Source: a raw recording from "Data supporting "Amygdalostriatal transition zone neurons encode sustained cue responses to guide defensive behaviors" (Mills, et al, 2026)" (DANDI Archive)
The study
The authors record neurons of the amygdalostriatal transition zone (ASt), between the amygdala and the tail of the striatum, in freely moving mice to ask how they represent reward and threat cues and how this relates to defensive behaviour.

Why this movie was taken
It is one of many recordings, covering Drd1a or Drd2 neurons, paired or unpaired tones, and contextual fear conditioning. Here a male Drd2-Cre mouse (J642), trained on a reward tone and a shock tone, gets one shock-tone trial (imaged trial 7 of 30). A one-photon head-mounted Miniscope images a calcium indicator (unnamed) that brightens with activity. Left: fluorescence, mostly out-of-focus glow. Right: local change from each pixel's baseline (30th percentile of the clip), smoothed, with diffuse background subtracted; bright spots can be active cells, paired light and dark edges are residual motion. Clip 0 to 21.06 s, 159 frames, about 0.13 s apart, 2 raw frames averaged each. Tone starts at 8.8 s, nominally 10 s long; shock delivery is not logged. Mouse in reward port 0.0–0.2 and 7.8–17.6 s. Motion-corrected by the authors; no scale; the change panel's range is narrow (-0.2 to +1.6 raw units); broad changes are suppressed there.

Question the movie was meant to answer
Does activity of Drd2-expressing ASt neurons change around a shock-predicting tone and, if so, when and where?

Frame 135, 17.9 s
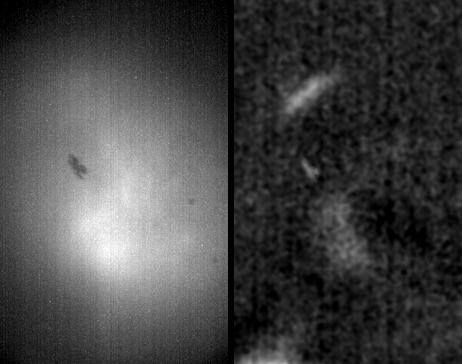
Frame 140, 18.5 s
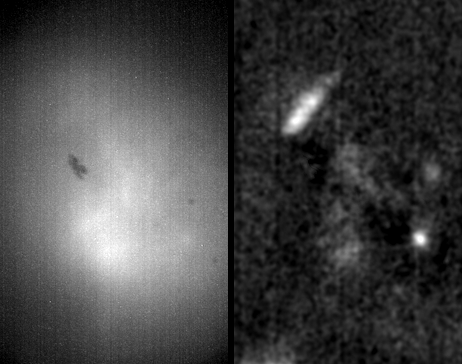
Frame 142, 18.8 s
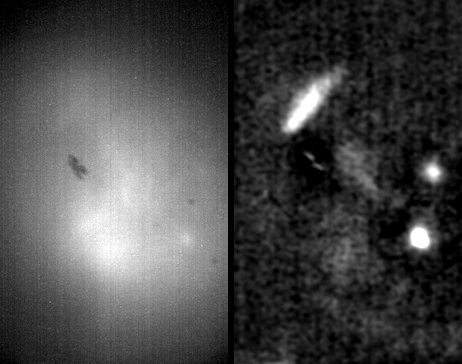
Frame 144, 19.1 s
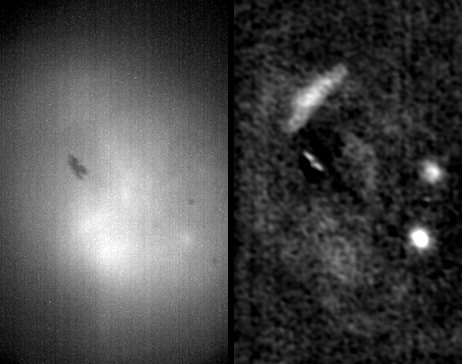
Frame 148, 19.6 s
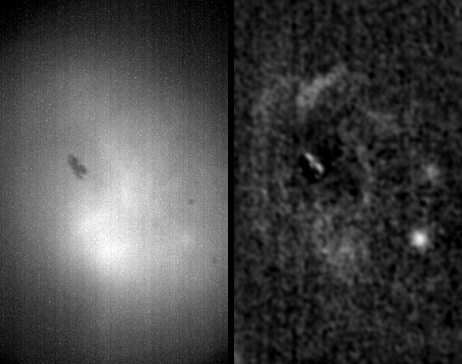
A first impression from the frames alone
Selective co-activation of separated Drd2 sites about 9.7 s into the shock tone, the strongest event of the clip. In the frames, the compact cell appears at 18.4-18.5 s, its neighbour becomes distinct by 18.8 s, and the elongated site surges over the same interval. All stay in place and fade by about 20 s. The compact cell saturates the change display and shows in raw fluorescence, yet was never clearly active earlier. Inference: a brief shared excitatory drive, such as an unlogged shock, late anticipation or a specific escape act, recruited a small ensemble. Running alone is a weak explanation, since the faster pre-port run did not activate the compact cell. Drd2 cells are often linked to action suppression, so firing during a run from the port is worth explaining.

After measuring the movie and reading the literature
Fear-region cells flash as shock tone ends
In one trial of one mouse, a few sites among Drd2 cells of a fear-related brain area lit up together about 0.1-0.3 s before the nominal end of a shock-warning tone; the shock or the animal's running could explain it, and neither could be tested here.

The deciding test could not be run: shocks are not logged, and no second shock-tone trial from this mouse is available. What follows is one event, in one trial, in one mouse.

Drd2 neurons of the striatum are usually linked to holding back action, so a burst of them while a mouse runs during a shock-warning tone deserves a check. The burst is real. In unsmoothed fluorescence a compact cell brightens by 4.5 units (about 5.5%), a neighbour by 1.5 and the lower-left part of an elongated source by 1.7. All three exceed noise at frame 140 (18.53 s) and peak by frame 142. A blind search puts 5 of the clip's 11 local transients in two frames, which chance timing gives with probability 0.0002 or less, although that test is post hoc. Image shift predicts at most 0.05 units.

Several findings narrow the first reading. The elongated source is not one unit: it is 50 by 15 pixels and its ends behave separately. Only the compact cell and the lower-left part were silent before; the neighbour and the upper part were active earlier. Another site and the diffuse glow join in. Outside the event the three sites are uncorrelated, so a fixed ensemble is not shown.

The cause is inferred. The source paper used 10 s tones, with the shock co-terminating in the preceding fear training, and reports subsets of Drd2 cells here responding to shock. In the adjacent ventral tail striatum, 79 of 201 indirect-pathway cells respond to foot shock and some to movement onset. A shock response is my best guess, at 50%. Against it, the rise begins 0.1-0.3 s before the nominal shock and needs a timing error that is plausible but unproven.

Movement, at 30%, is stronger than I first judged. With the event removed, running speed still correlates with the glow (0.77) and the neighbour (0.62). The compact cell follows speed weakly (0.47) and stays flat in the fastest bin, so speed alone explains it poorly.

Nor is a cluster of transients special to shock. Four reward-tone or unpaired trials show none at tone end at strict thresholds, a few at a loose one, and clusters as large as this at other times.

Both leading explanations are in print for these or neighbouring cells, the nearest opened paper being the source itself, PMC13592531. Only coordinated firing before the shock would be new, and I give that 6%. It needs shock times and the mouse's remaining shock trials.

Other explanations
1. MOVEMENT: run from the port or a specific dash, about 30%. For: speed 277 and 247 px/s in the event bins; excluding those two of 20 bins, speed still correlates with diffuse glow (Spearman 0.77), the neighbour (0.62, p about 0.01), the upper elongated part (0.45) and weakly the compact cell (0.47, p about 0.05); Adora+ ventral tail striatum cells respond to movement onset. Against: the lower elongated part does not (-0.09); the compact cell is flat in the 710 px/s bin (0.5 sd against 10.9 in the event); rise comes 0.9 s after port exit; the source reports ASt firing (electrophysiology) not aligned to freezing or darting bouts.
2. LATE ANTICIPATION or cue-end activity, about 15%. For: literal timing. Against: sites are silent through most of the tone; one trial cannot show timing.
3. CHANCE overlap, about 4%. Against: p<=0.0003, post hoc.
4. MOTION, illumination or display artefact, about 1% for the local sites. Against: shift test; visible in unprocessed fluorescence. Motion or focus may add to the diffuse step.

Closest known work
NEAREST, opened: PMC13592531 (source): same cells, task and indicator (GCaMP7f); sustained CS-shock responses and unpredicted-shock responses (S14). Differs: averages over trials and cells. What is left as new: only a single-trial grouping and a possible 0.1-0.3 s lead, neither established here.
PMC9897731 (opened): adjacent ventral tail striatum; 79/201 Adora+ cells responded to foot shock, a subset to movement onset, more during the tone; activity higher in movement than freezing. Differs: region, Adora2a-Cre, classical fear conditioning.
PMC13684785 (opened, passages; preprint): rats, enkephalin signals moving from shock to cue, ASt as source; a released peptide, not Drd2 calcium.
PMC12844889 (abstract only): nearby indirect-pathway cells are co-active in spontaneous movement, likely from shared input; striatum.
PMC10435545 (abstract only): dorsal striatal indirect-pathway cells and behaviour.

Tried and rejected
COULD PROCESSING MAKE IT? Averaging two raw frames blurs onset by about 0.13 s but cannot create the event. The change panel's 3-frame smoothing and saturation were avoided by using fluorescence. The 30th-percentile baseline and background subtraction can deepen dark surrounds, not make a 5.5% fluorescence rise. One-photon projection mixes depths, so a "site" may hold several cells. Excerpting one trial of 30 prevents any claim of regularity.
Motion: three fixed marks tracked, shift simulated; too small.
Repeated frames: none.
Uniform illumination step: glow step is tissue-shaped (r about 0.83 with baseline), near zero in the upper corners, and 1-2 frames after local onset.
Elongated source as one cell: rejected on size and separate time courses.
Speed as sole driver of the compact cell: weakened, not excluded.
My earlier confidence in a shock (55%) was lowered after the speed test and after finding equal-sized clusters elsewhere in control movies.

